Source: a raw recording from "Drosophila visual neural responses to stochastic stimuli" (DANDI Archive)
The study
The authors changed ion channel expression in single cell types of the fly's motion-detection circuit to ask how the timing of excitatory and inhibitory inputs affects the speed tuning of motion detection. Tm3 is an excitatory medulla input to the direction-selective T4 cells, which respond to moving light edges.

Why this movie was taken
It is one of many recordings of Tm3 activity during visual stimulation, made in control flies and in flies with altered channel expression. This living female carries RNAi against the potassium channel slowpoke in Tm3. Tm3 neurons express GCaMP6f (grey, brighter when calcium rises), imaged in the optic lobe by two-photon microscopy (930 nm); the file label includes "Axons". One panel, 195 frames, 0 to 59.69 s, from the middle of a longer recording. Each frame averages 4 raw frames (about 0.31 s, taking 13 Hz as the true rate; the series header says 3 Hz), so faster changes are blurred. Smoothed by 1 px, fixed contrast, no bleaching correction. Frames appear already motion-corrected, which can leave jumps or black margins. The stimulus during the clip is not stored; horizontal stripes or uniform flicker are probably stray stimulus light. Scale and orientation are unknown. The clip was not chosen for its content and may be uneventful.

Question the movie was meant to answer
How does calcium in Tm3 neurons with slowpoke RNAi vary over time and between parts of the field during a visual stimulus session?

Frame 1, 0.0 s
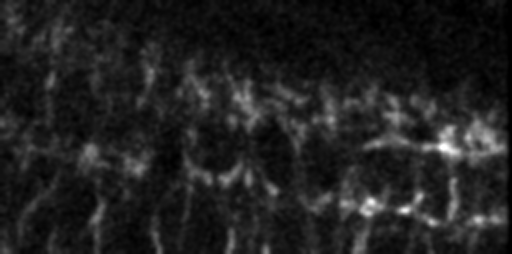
Tm3 neurons carry brightness-increment (ON) signals through the fly's medulla. From other work, each Tm3 collects input from L1, and also L5, through wide collaterals in the outer layers M1 and M5, forms arbors in M9 and M10 where it is a putatively cholinergic input to T4 dendrites (PMC5435463), and sends its axon on to the lobula (PMC4496578). T4 combines this excitation with inhibitory inputs from neighbouring points in space, so Tm3 timing may help set which speeds T4 prefers. Slowpoke is a calcium-activated potassium channel that normally helps repolarise the membrane; knocking it down could prolong or reshape Tm3 depolarisation and the calcium entry that follows, though the direction of the effect cannot be assumed.

Here the Tm3 population shows its repeated, layered architecture: arbors spread in two roughly parallel strata joined by thin crossing neurites. The broad stratum borders a nearly unlabelled zone, so it is probably the inner M9/M10 arbor that contacts T4. The thinner stratum is then probably M5, and the neurites leaving it on the far side probably run toward M1 and are not lobula axons. GCaMP6f is brightest in swellings, some perhaps presynaptic, and in arbors toward one end of the strata. That unevenness may reflect calcium, sensor expression or how the plane cuts each cell. One frame cannot establish whether any Tm3 is responding.

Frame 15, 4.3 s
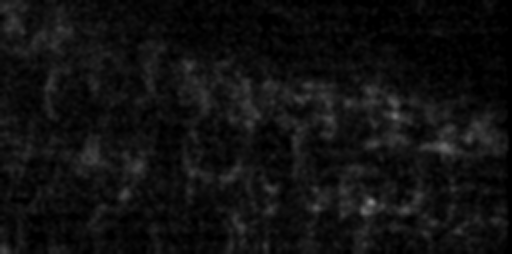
The Tm3 population went through several brief, shared calcium rises and then lost most of its calcium together. GCaMP6f peaked near 0.3, 1.2, 2.2 and 3.4 s, with troughs near 0.9 and 2.8 s, in both strata, the neurites joining them and the neurites leaving the thin stratum. Each arbor kept its shape and place. That fits many columns being depolarised and released together within a second, with calcium entering through voltage-gated channels, as a fluctuating luminance signal would cause. Spontaneous shared activity remains possible, because no stimulus record exists.

The fall after 3.4 s is longer and deeper. The signal roughly halves every 0.3 s, so by 4.3 s both strata, the crossing neurites and the neurites toward M1 are dim. The main arbors and swellings can still be recognised in their earlier positions, so falling calcium explains the dimming better than the brain leaving the focal plane. Shared excitation probably ended, calcium channels closed, and extrusion and buffering removed what remained. The sensor's own decay shapes this course too. At the brighter end the crossing neurite and neighbouring arbor patch lose their signal slightly ahead of arbors midway along the broad stratum.

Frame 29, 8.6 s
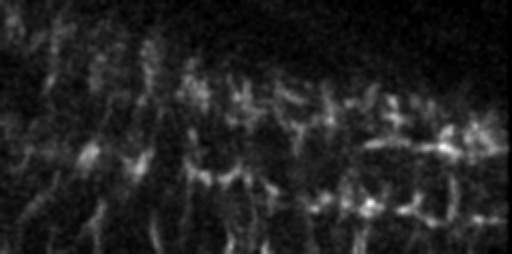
The Tm3 population spent about four seconds at low calcium, then depolarised together. From 4.9 to 8.0 s GCaMP6f stayed near a floor in both strata, without the sub-second fluctuations seen before. At 8.3 s it lifted slightly, and by 8.6 s swellings, crossing neurites and the neurites toward M1 had surged.

The arbors that light up at 8.6 s are those faintly outlined during the dim period, in the same places, so renewed calcium entry across many columns explains the change better than a brain returning to focus. Almost no labelled process loses brightness as the rest gain it. The abrupt onset, without a gradual build-up, suggests excitation arriving from outside the Tm3 cells, probably from a change in the visual stimulus.

A small oblique process just beyond one thin-stratum swelling, conspicuous through the dim period, is hard to see at 8.6 s. It keeps nearly the same brightness while its surroundings roughly double, so it is probably a weakly responding structure hidden by brighter neighbours. A slight focal movement may add to this. Frame averaging blurs the onset, so no slowpoke effect can be read from it.

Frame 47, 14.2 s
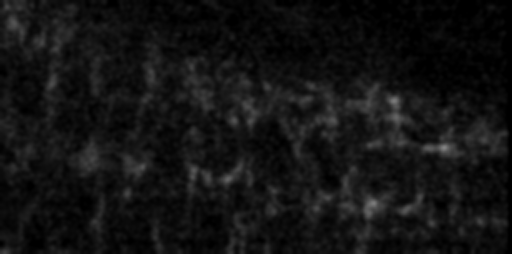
The Tm3 population held raised calcium for about five seconds, then lost most of it together. GCaMP6f fell sharply for one frame at 9.2 s, recovered by 9.5 s and climbed unevenly to its highest level near 12.3 s. It began to ease by 13.2 s, fell steeply at 13.8 s and was low by 14.2 s. Both strata, the crossing neurites and the neurites toward M1 changed together while arbors kept their shapes. Fluctuating shared drive, repeatedly opening and closing calcium channels in many columns, explains this best.

This bright-dim-bright-dim sequence probably reflects alternating visual epochs. Faint stray light outside the labelled tissue, probably from the stimulus screen, flickers from 8.6 to 13.2 s but was steadier, at an intermediate level, in the dim period before. That suggests a flickering stimulus alternating with a steady background, not necessarily darkness; scattered GCaMP6f light could contribute to the bright flickers.

The crossing neurite and arbor patch at the brighter end dim by about 13.5 s, when arbors midway along the broad stratum are still bright. Local drive or clearance may differ there, or the plane may shift slightly.

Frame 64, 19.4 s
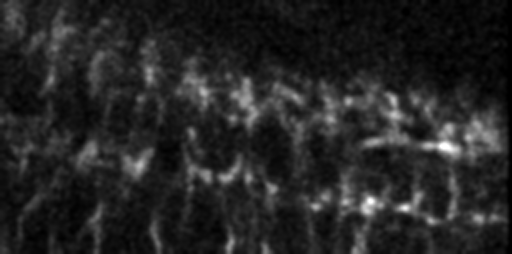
The Tm3 population completed a second low-calcium phase and then depolarised together again. GCaMP6f kept falling after 14.2 s, reached its floor by about 15.4 s and stayed there until 18.2 s, with only a slight lift at 18.5 s. At 18.8 s it doubled in one frame, then built to 19.4 s in swellings of both strata, crossing neurites and the neurites toward M1. This rise comes about 10 s after the previous one, and the two collapses are also about 10 s apart. Such a regular cycle fits alternating stimulus epochs: excitatory input would open calcium channels in many columns at its start, and calcium would be cleared once that input ended.

The arbor patch and crossing neurite at the brighter end reach most of their response at 18.8 s, about half a second before arbors midway along the broad stratum catch up. Columns may receive different local luminance, or respond at different speeds.

The small oblique process beyond a thin-stratum swelling stands out when neighbours are dim and is masked when they brighten, without itself losing brightness. It therefore gives no sign of an opposite calcium response.

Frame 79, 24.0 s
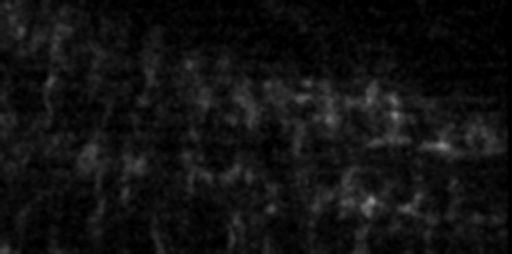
The Tm3 population passed through a series of shared calcium transients, then dropped into its third low phase. GCaMP6f eased to 20.3 s, rose to a sharp peak at 21.5 s, fell by almost a third in the next frame and climbed again to 22.8 s. It then stepped down at 23.1 s and collapsed by 24.0 s. Both strata, the crossing neurites and the neurites toward M1 shared these changes while staying in place, so common drive that rises and falls within a second explains them better than movement. A randomly fluctuating stimulus could produce this.

Collapses near 4, 14 and 24 s are about 10 s apart, which strengthens the case for a repeated stimulus cycle: excitation would end with the stimulus epoch, calcium channels close and calcium be cleared.

The loss is uneven. The crossing neurite and arbor patch at the brighter end have already lost about half their signal by 23.1 to 23.4 s, ahead of arbors midway along the broad stratum. Local drive or calcium clearance may differ there. A slight focal drift late in the phase is also possible, so this lead cannot be assigned to slowpoke loss.

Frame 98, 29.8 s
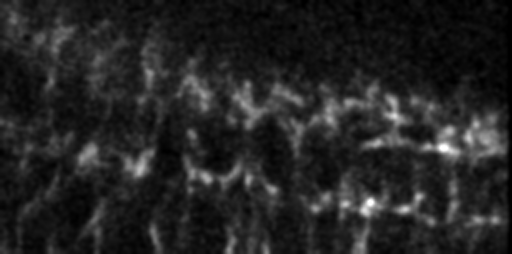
The Tm3 population went through a full low-calcium phase and then answered renewed excitation in two steps. GCaMP6f reached its floor by about 24.6 s and stayed there to 28.0 s. It then rose weakly across both strata at 28.3 to 28.6 s and fell back at 28.9 s, before surging by 29.8 s in swellings, crossing neurites and the neurites toward M1.

The weak first rise falls about 10 s after the previous onset, so it was probably the true start of the stimulus epoch, with the large response delayed by what the stimulus did next. Faint stray light, probably from the screen, supports this: it brightens at 28.3 to 28.6 s, is dim from 28.9 to 29.5 s and brightens again at 29.8 s. Tm3 calcium may therefore be following luminance increments within the epoch, as expected of an ON cell, though scattered GCaMP6f light could add to the last brightening.

A crossing neurite at the brighter end brightens along the path it faintly marked before, which supports real calcium entry. Almost no process dims as the others gain, so a focal shift is not needed to explain the surge.

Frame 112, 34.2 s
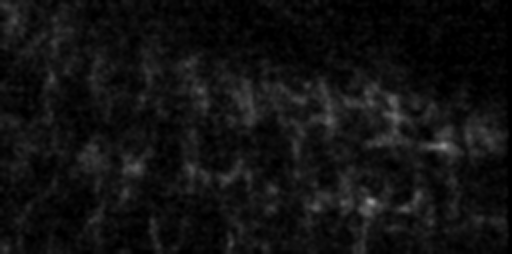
The Tm3 population's high phase was a series of large shared calcium transients, and it ended in a fourth collapse. GCaMP6f fell at 30.2 s, peaked at 30.8 s and fell again to a deep trough at 31.4 s. It returned to a high plateau from 31.7 to 32.3 s, dipped at 32.6 s and reached its strongest level near 33.2 s. The troughs lose about half of the peak brightness and recover within 0.3 to 0.6 s. Both strata, the crossing neurites and the neurites toward M1 share them while staying in place, so common fluctuating drive explains this better than displacement. Stochastic luminance changes could repeatedly open and close calcium channels across columns.

The changes are not fully uniform. At 32.3 s the arbor patch and crossing neurite at the brighter end are already down, when arbors midway along the broad stratum remain bright. The same happens at 33.5 s. Local drive, calcium clearance or slight focal drift could cause this.

Calcium fell steeply from 33.5 s, and by 34.2 s nearly everything was dim, keeping the roughly 10 s cycle. The small process beyond a thin-stratum swelling again shows only because its neighbours have faded.

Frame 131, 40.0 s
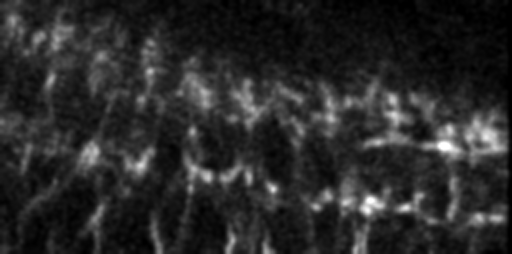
The Tm3 population completed a fourth low-calcium phase, then depolarised together again in two steps. GCaMP6f fell to its floor by about 35 s and stayed there to 38.2 s, without the shared fluctuations of the preceding high phase, as expected if excitatory drive was steady or withheld. It began to lift at 38.5 s, jumped at 38.8 s and reached a first peak at 39.1 s in both strata, crossing neurites and the neurites toward M1. The onset keeps the roughly 10 s cycle.

Calcium then sagged to 39.7 s before rising by more than half in one frame to 40.0 s. The sag was deepest at the brighter end, where the arbor patch had led the first rise and the crossing neurite lost about half of its signal, while the neurites and arbors toward the dimmer end changed less. Columns may therefore follow the same drive with somewhat different gain or timing, though sensor level and small focal changes could contribute.

The crossing neurite strengthens along its faint earlier path, supporting a real calcium rise. The small process beyond a thin-stratum swelling does not dim as its neighbours brighten, so it offers no evidence against this.

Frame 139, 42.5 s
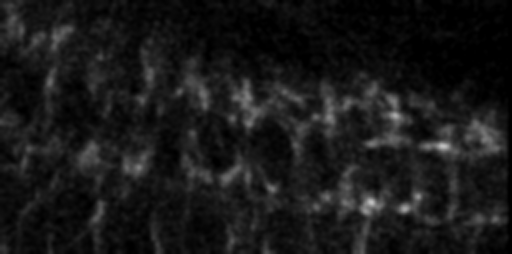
The Tm3 population kept high calcium to 41.8 s, then lost about half of its signal in two frames. GCaMP6f eased slightly at 41.2 s, recovered and peaked at 41.8 s, then fell by 42.2 s and again by 42.5 s across both strata, the crossing neurites and the neurites toward M1. Arbors and the crossing neurite at the brighter end dim in place, so falling calcium explains this better than displacement: shared excitation probably weakened, letting clearance outpace calcium entry.

This drop precedes the collapse expected near 44 s, so it more likely resembles the temporary trough at 31.4 s than the end of the phase. Only a rebound would show that.

The loss is largely shared. Arbors midway along the broad stratum, swellings in the thin stratum and the neurites toward M1 all fall to a similar fraction of their usual response, between about 40 and 50 percent. The crossing neurite and arbor patch at the brighter end fall slightly further. The fall therefore gives little sign that the processes of one layer clear calcium faster than those of another.

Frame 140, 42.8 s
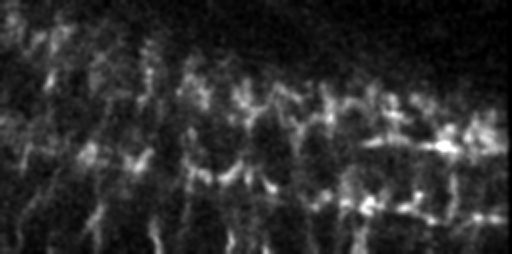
The Tm3 population rebounded together within one 0.3 s frame, so the preceding drop was a brief trough inside the high phase, as suspected, and not its end. GCaMP6f rises to nearly twice its trough level in both strata, in the crossing neurite at the brighter end and in the neurites toward M1. All of these stay in place, which fits renewed shared excitation reopening calcium channels across many columns. GCaMP6f can follow a rise this quick, but frame averaging hides its true onset and any slowpoke effect on it.

The gain is uneven only in size. Swellings and arbors at the brighter end increase most in absolute terms, as expected where the signal starts brighter, and the thin link between thin-stratum swellings there becomes visible.

Almost no labelled process dims in this step. Toward the dimmer end, a long vertical neurite brightens along its whole length, and one bright segment simply comes to dominate it. A uniform calcium rise can therefore account for both the drop and the recovery without a focal shift.

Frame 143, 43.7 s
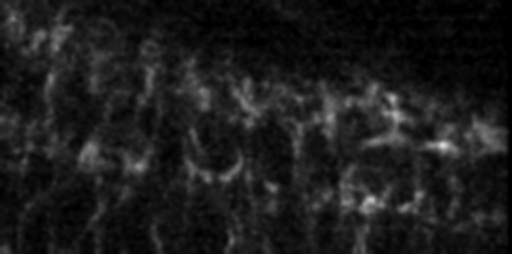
The Tm3 population is probably leaving its high-calcium phase for the fifth time. GCaMP6f dipped at 43.1 s and recovered by 43.4 s, a short shared fluctuation like earlier ones, then fell steeply by 43.7 s in both strata, the crossing neurites and the neurites toward M1. The timing matches the collapse expected near 44 s, so excitatory drive probably ended with the stimulus epoch, letting clearance outpace calcium entry. A rebound would instead make this another trough.

The fall reaches nearly every labelled process. Toward the dimmer end, vertical neurites dim along their whole length while keeping their paths. That is what a shared calcium fall should do, and it gives no sign that displacement is needed to explain the change.

The depth of the fall differs, however. The crossing neurite and arbor patch at the brighter end retain about a third to two fifths of their usual response, while arbors midway along the broad stratum retain just over half. These columns may lose drive earlier or clear calcium faster. The 0.3 s frames and the sensor's decay prevent either from being measured, or linked to slowpoke loss.

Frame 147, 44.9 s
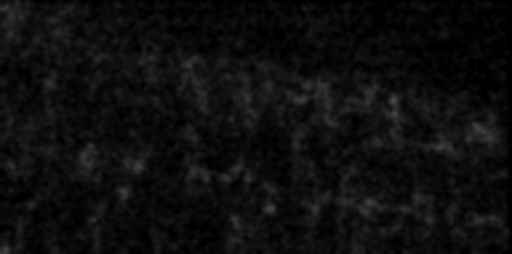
The Tm3 population has now left its high-calcium phase, as the fifth collapse in the roughly 10 s cycle. Unlike the troughs at 42.5 and 43.1 s, this fall has no rebound: GCaMP6f keeps declining for over a second across both strata, the crossing neurites and the neurites toward M1. The loss is largest by 44.3 s and slower towards 44.9 s, at first removing around half of the remaining response every 0.3 s. That decelerating course fits calcium channels closing as shared excitation ends, with pumps and buffers then clearing the remainder, although the sensor's own decay also shapes it.

Many structures fade in place. The flat process along the edge of the broad stratum stays visible longer than its neighbours only because it started brighter: as a fraction of its own response it falls slightly faster than arbors midway along that stratum. The small process beyond a thin-stratum swelling becomes conspicuous again, but it too dims slightly, so it is being unmasked and is not gaining calcium. Without controls, the decay cannot be assigned to slowpoke knockdown.

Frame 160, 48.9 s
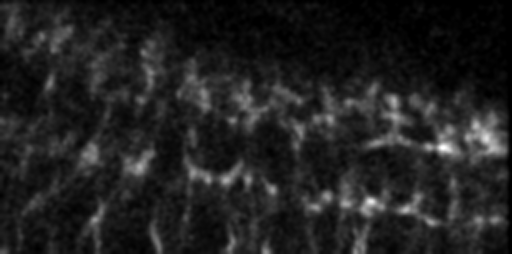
The Tm3 population spent about four seconds with little calcium entry, then depolarised together again, keeping the roughly 10 s cycle. GCaMP6f sat near its floor to 48.3 s, with only a weak lift around 46.8 to 47.1 s that barely exceeds frame-to-frame noise and may not be a calcium event. It lifted at 48.6 s, and by 48.9 s swellings in both strata, crossing neurites and the neurites toward M1 had surged. The low phase gave no gradual build-up, so returning shared excitation probably opened calcium channels abruptly. The rise is quicker than the preceding decelerating fall, but GCaMP6f's slower decay could produce that asymmetry without any slowpoke effect.

The flat process along the edge of the broad stratum, the last to disappear, is again among the brightest, supporting the view that it simply starts brighter.

The small process beyond a thin-stratum swelling varies within the low phase by no more than its usual noise. It keeps about the same brightness through the surge, while its surroundings rise to obscure it. It therefore looks like a weakly responding structure, with neither an opposite calcium response nor a focal shift required.

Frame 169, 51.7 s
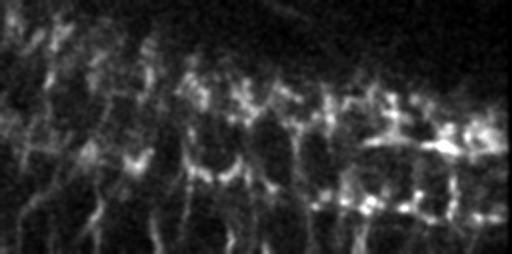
The Tm3 population stayed in its high-calcium phase, where shared drive rose, weakened and then returned more strongly. GCaMP6f climbed from 48.9 s to a first peak at 49.5 s, slid in both strata to 50.2 to 50.5 s, recovered by 50.8 s and reached a higher level at 51.7 s. The arbors, swellings and brighter-end crossing neurite keep their places, so calcium entry across many columns explains this better than displacement. Successive transients may also add up, because GCaMP6f decays slowly.

The modulation is uneven. The crossing neurite and arbor patch at the brighter end swing most: the neurite loses more than half of its response between 49.5 and 50.5 s and then roughly triples by 51.7 s. Arbors midway along the broad stratum only dip slightly and gain about half as much again. Those brighter-end processes may follow luminance changes with higher gain or faster recovery, perhaps because they serve a different part of visual space. Small focal changes could exaggerate the contrast, and without control flies the difference cannot be linked to slowpoke.

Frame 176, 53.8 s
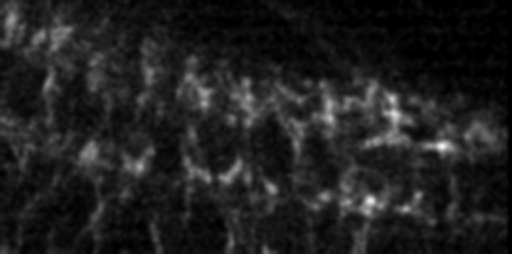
The Tm3 population lost calcium in two steps and is probably starting its sixth collapse. GCaMP6f held near its peak to 52.0 s, fell in both strata from 52.3 s, stayed at an intermediate level and recovered slightly at 53.5 s before dropping again by 53.8 s. Weakening shared drive would let clearance outpace calcium entry. The last drop falls near the time expected from the 10 s cycle, but only a lack of rebound would distinguish it from another trough.

The brighter-end crossing neurite and neighbouring arbor patch lose most, and lose it early: by 52.6 s they are near three fifths of their usual level, while arbors midway along the broad stratum remain above four fifths. By 53.8 s the neurite is lower still. Responses may decay earlier there, although sensor level and focus could also contribute.

Structures fade in place. Thin-stratum swellings toward the dimmer end follow the shared course, weakening by 52.6 s, brightening again at 53.5 s and dimming at 53.8 s, so their changes need only the common calcium signal. Neither step isolates slowpoke's effect.

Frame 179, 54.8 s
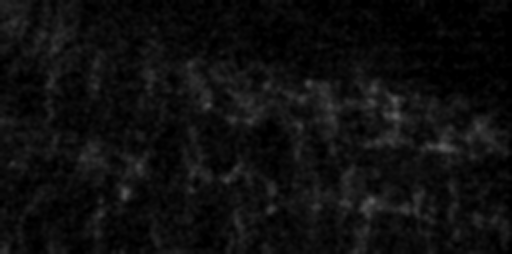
The Tm3 population has now left its high-calcium phase, so the drop at 53.8 s was the start of the sixth collapse and not another trough. GCaMP6f falls most by 54.2 s, then more gradually to 54.8 s, in both strata, the crossing neurites and the neurites toward M1. With no rebound and the roughly 10 s spacing kept, this fits shared excitation ending, calcium channels closing, and extrusion and buffering removing what remains. The sensor's own decay also contributes to that slowing.

At the brighter end, the branched broad-stratum arbor and flat process fade in place, supporting a real calcium fall. The flat process again outlasts its neighbours but is dim by 54.8 s, as expected if it simply starts brighter.

The small process beyond a thin-stratum swelling dims from 54.2 to 54.5 s and brightens by about a fifth in the single frame at 54.8 s, as its surroundings fade. A one-frame change of this size could be noise or a slight focal movement, and is too brief to show a locally opposite calcium response. The decay still cannot reveal slowpoke's effect without controls.

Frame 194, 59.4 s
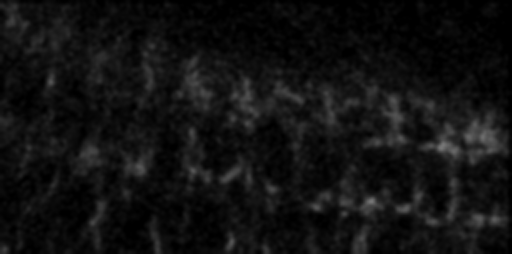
The Tm3 population passed through its sixth low-calcium phase and is beginning to depolarise again, keeping the roughly 10 s cycle. GCaMP6f settled at its floor by about 56 s and stayed there to 57.8 s. It lifted at 58.5 s, rose modestly across both strata to 58.8 to 59.1 s and slipped slightly by 59.4 s, still well below the level of earlier high phases. Swellings, crossing neurites and the neurites toward M1 share the rise in place.

This weak start resembles the one near 28.6 s, which also came about 10 s after the previous onset and was followed by a short decline. Returning shared excitation has probably begun to open calcium channels in many columns, with the size of the first response set by how bright the stimulus happened to be.

At 59.4 s the brighter-end crossing neurite and arbor patch keep rising while arbors midway along the broad stratum slip, so the columns are not perfectly in step. The small process beyond a thin-stratum swelling fluctuates within its usual noise.

The repeated cycle supports stimulus-locked Tm3 activity, but without stimulus timing or controls, slowpoke's effect remains unresolved.

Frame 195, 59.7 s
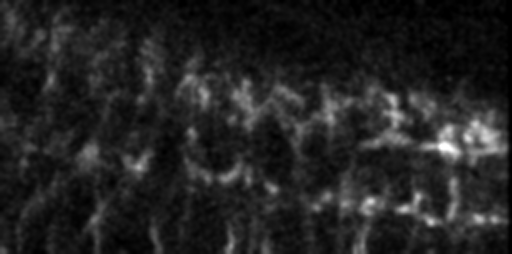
The Tm3 population now takes the main step of its calcium rise: within one 0.3 s frame GCaMP6f roughly doubles across arbors and swellings of both strata, the crossing neurites and the neurites toward M1. Shared excitation arriving across columns would open calcium channels in many Tm3 cells together, although averaging blurs the onset. The weak rise of the preceding second shows that the cells were already receiving some drive, so this is probably a stronger luminance increment within an epoch that had begun.

The brighter-end crossing neurite, arbor patch and flat process strengthen in place and reach about their usual high-phase level at once, while arbors midway along the broad stratum reach about three quarters of theirs. The brighter end thus leads the rise, as it did near 18.8 s.

Almost no labelled process dims. Midway along the thin stratum an oblique segment joins a continuous arc, and the vertical process beside it also brightens along its length, so a shared calcium rise explains both without a focal shift. The clip ends before a peak can be identified, and without controls the rise cannot be tied to slowpoke knockdown.

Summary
Tm3 neurons carry ON signals through the medulla and excite T4, so the timing of their depolarisation, and the calcium entry that drives transmitter release, may help set T4 speed tuning. Here GCaMP6f in both Tm3 strata (probably M9/M10, which contacts T4, and M5), the crossing neurites and the neurites toward M1 alternated between high and low states about every 10 s. Collapses came near 4.1, 14.1, 23.9, 34.0, 44.0 and 54.3 s. Rises began near 8.3, 18.6, 28.3, 38.5, 48.6 and 58.5 s; the third and sixth started weakly and surged only at 29.8 and 59.7 s. Probably shared excitation opened calcium channels in many columns, then ended and let clearance dominate, with the signal at first roughly halving every 0.3 s. High phases were not flat: calcium dipped and rebounded within a second, for example at 31.4 to 31.7 s and 42.5 to 42.8 s. Arbors dim and return in place and nearly all processes change in the same direction, so calcium is the main explanation. In-plane movement was slight, and small focal changes could still add to local differences.

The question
The movie answers this partly. Over time, Tm3 calcium alternated between about 5.5 s high and 4.5 s low, with large shared fluctuations inside high phases: compare 24.0 s (low), 42.5 s (trough) and 51.7 s (strong high). Across the field, one shared time course accounts for most of the change (87 percent of the variance), and most regions brightened three- to fivefold. The crossing neurite and arbor patch at the brighter end were the main exception: they often led rises, swung more within high phases and, in all six cycles, fell before arbors midway along the broad stratum. Stimulus locking is likely. Another fly with the same RNAi alternates with the same 10 s period, and a genetic-control fly shows rises recurring about every 10.5 s, so the cycle itself is not a slowpoke effect. Without stimulus timing and matched measurements in controls, no feature here can be assigned to the knockdown.

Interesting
1. Calcium dips and rebounds within high phases (31.4 to 31.7, 42.5 to 42.8, 50.5 to 51.7 s) are shared across strata. Tm3 is probably following rapid changes in luminance: faint stray light outside the tissue also flickers in high phases but holds a steadier, intermediate level in low ones, which suggests a steady background and not darkness between epochs. I am moderately sure, since scattered GCaMP6f light contributes. Faster imaging aligned to the stimulus would test it.

2. Weak lifts near 28.6 and 58.8 s come about 10 s after the previous onsets and precede the surges. They are probably the true start of the stimulus epoch, when the first increments happened to be small; stray light brightened, dimmed and brightened again in step with the lift, pause and surge from 28.3 to 29.8 s. I have moderate confidence. Repeating one stored stimulus sequence would show whether the same lifts recur.

3. Brighter-end processes fall earlier than their neighbours. Different positions in visual space, faster local clearance or a small cycle-locked focal drift could explain this, and I cannot choose between them. Mapping receptive fields, with a calcium-insensitive marker, would decide. By contrast, a small process beyond a thin-stratum swelling that seems to appear in low phases stands nearly as far above its surroundings in both states. It is probably a weakly responding structure masked by bright neighbours, so it does not show an opposite calcium response.

